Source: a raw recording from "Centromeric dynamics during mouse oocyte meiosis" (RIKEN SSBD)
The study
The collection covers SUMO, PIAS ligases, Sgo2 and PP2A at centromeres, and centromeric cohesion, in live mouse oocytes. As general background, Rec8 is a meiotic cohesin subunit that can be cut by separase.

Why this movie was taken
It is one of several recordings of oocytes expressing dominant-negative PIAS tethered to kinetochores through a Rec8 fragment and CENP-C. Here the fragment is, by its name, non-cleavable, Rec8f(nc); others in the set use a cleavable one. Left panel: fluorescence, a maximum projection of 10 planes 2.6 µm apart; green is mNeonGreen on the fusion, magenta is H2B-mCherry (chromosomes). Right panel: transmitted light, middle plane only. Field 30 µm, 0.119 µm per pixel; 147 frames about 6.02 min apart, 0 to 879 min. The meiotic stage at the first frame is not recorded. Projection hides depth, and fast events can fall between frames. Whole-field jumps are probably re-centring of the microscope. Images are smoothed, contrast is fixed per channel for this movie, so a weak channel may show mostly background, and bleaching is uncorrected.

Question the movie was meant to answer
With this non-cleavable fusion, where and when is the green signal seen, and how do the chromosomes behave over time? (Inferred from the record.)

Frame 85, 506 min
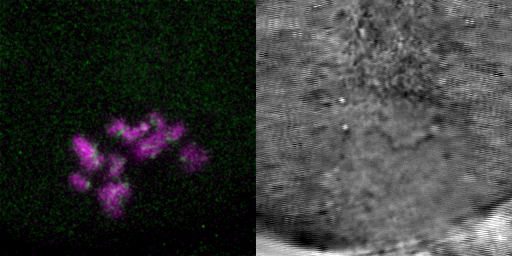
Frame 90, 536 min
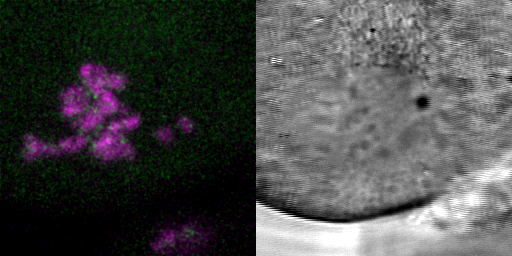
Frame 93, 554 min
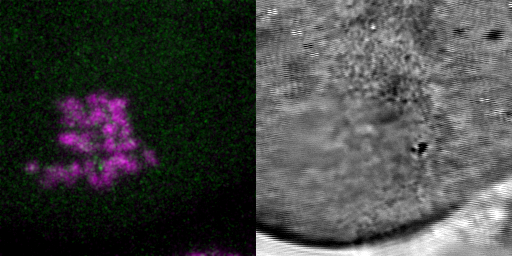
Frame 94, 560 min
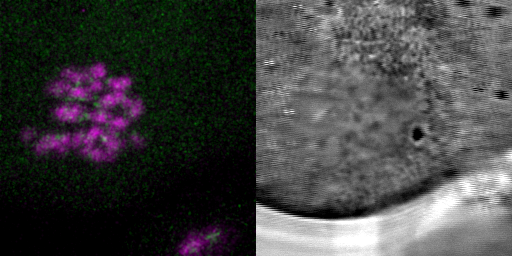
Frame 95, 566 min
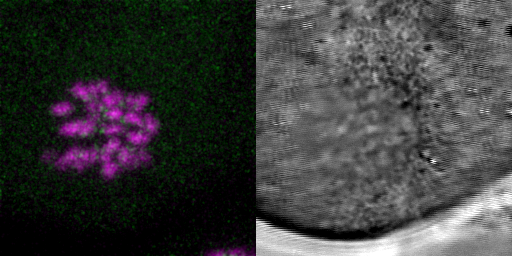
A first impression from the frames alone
One outlier is replaced by two half-sized bodies that return separately. Seen: one outlier at 518-530 min becomes two bodies about 3 µm apart at 536 min. By the earlier measurement each has about half its H2B. They then move inward at different times. Known: sisters should stay joined at centromeres until anaphase II. Inference: one dyad probably lost centromeric cohesion early, with no general anaphase. Two stacked small dyads remain possible.

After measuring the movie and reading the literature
Outlying egg chromosome probably becomes two lone sisters
In one egg, soon after its first meiotic division, one chromosome-sized body beside the main group was replaced by two bodies of about half its DNA signal that drifted apart and rejoined separately, most simply two sister chromatids that had already lost their join, though one or two bodies at the start could not be told apart.

The two decisive tests, separate depth planes before the split and centromere foci per body, could not be made: this copy is a projection and the green signal is too weak. What follows is one event in one oocyte.

After meiosis I an egg holds 20 dyads, each two sister chromatids joined at the centromere until anaphase II. Here one body stands apart from the egg chromosomes until 530 min, and at 536 min two smaller ones lie on that side. The single body reads 68-69 units of H2B in frames 87-89, the two that follow 41 and 36. They are 2.8 µm apart with no H2B between them, then 3.8 µm, and rejoin at different times. Readings that fit less well: 101 at frame 85 beside the group, and 29 for the outer body at frame 92.

Each small body is 0.39-0.50 of a mean dyad, depending on the mask. As a control I measured meiosis I chromosomes in the same six movies: 4 of 626 isolated bodies read below 0.5, and no frame of 187 had two below 0.45. Projection and gaps between planes therefore seldom halve a whole chromosome, although bivalents are larger than dyads and the control is imperfect. From known chromosome sizes, two such small dyads at once are unlikely in a normal egg. Two sister chromatids is the best reading, at about 75%; two small overlapping dyads is the main rival at about 15%.

Projection could have made two separate bodies look like one before frame 90. L18 probably shows this: small bodies apart at frames 124-125, one bilobed body at 127-131, then two again. So frame 90 shows a parting; when cohesion was lost is untested.

Simultaneous half-sized bodies recur in 2 of 5 other movies, L24 and L18, but not in L8, L50 or L21. A clean one-to-two replacement recurs in none. L18 carries the cleavable fusion and has the most such frames of the five, which speaks against calling this specific to the non-cleavable fusion. Cause and mechanism remain untested.

The probable source, Ding et al. 2018, was not readable; a paper citing it says SUMO and PIAS maintain pericentromeric cohesin after anaphase I (PMC12436617), so early sister separation would be expected. The nearest paper opened, PMC9858517, already films splitting, dispersal and return of single chromatids in mouse eggs with reduced Rec8. What is left as new is at most one example under another perturbation. The original z-stacks around frames 85-91 would decide whether the earlier body was one or two.

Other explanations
1. Two small whole dyads overlapping, then parting, about 15%. For: projection, 2.6 µm planes, unsharp body at 85-88. Against: both near half a mean dyad in frame 90, outer again in 91; 0 of 187 control frames give two below 0.45.
2. One dyad stretched but still joined, about 5%. Against: no H2B bridge, widening gap, separate return. A thin linkage without H2B is not excluded.
3. Exchange of bodies between frames, about 4%. For: 6 min gaps and a field shift between 89 and 90. Against: the nearest candidate is full-sized (74-84).
4. Noise, bleaching, repeated frame or polar-body material, about 1%. Against: signal far above empty discs, frames differ, polar body separate.
Cause: the non-cleavable fusion is plausible but untested, and a count speaks against specificity: cleavable L18 has the most simultaneous half-sized frames of the five opened (7 of 47), non-cleavable L8 has none. Imaging, expression or incomplete rescue are open.

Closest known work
PMC9858517, the nearest (passages read): live mouse metaphase II eggs with partial Rec8 degradation; sisters separate gradually without anaphase, disperse, and about 62% of misaligned chromatids return. Same: splitting, dispersal, return, H2B imaging. Differs: Rec8 degraded in arrested eggs, not PIAS inhibition soon after anaphase I.
PMC8629431 (passages read): live mouse oocytes whose chromosomes lacking centromeric Rec8 become single chromatids after meiosis I. Same outcome and stage; differs in using TEV cleavage.
PMC12436617 (passages read): cites Ding 2018; finds single sisters after meiosis I when separase is uninhibited. Different perturbation.
PMC3149067 (opening only): uncoordinated chromatid separation in extended mitotic metaphase.
Left as new: at most one filmed example under PIAS inhibition; no new principle.

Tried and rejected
- Counting mNeonGreen foci per body: too weak.
- Histograms of isolated bodies: include merged dyads and polar-body pieces, so not used to rank constructs.
- Comparing constructs: simultaneous half-sized bodies in 2 of 3 non-cleavable movies (main, L24; not L8) and 1 of 3 cleavable (L18); too few, unequal in length, and unable to show a difference.
- L18 as a clean repeat: rejected, small bodies were apart before they looked joined.
- Late half-sized bodies in the main movie (frames 122, 128-130): consistent with more single chromatids, identity not tracked.
- Stricter cut of 0.45 for frame 90: only one of two bodies passes with the a check mask, both pass or equal it with a check.

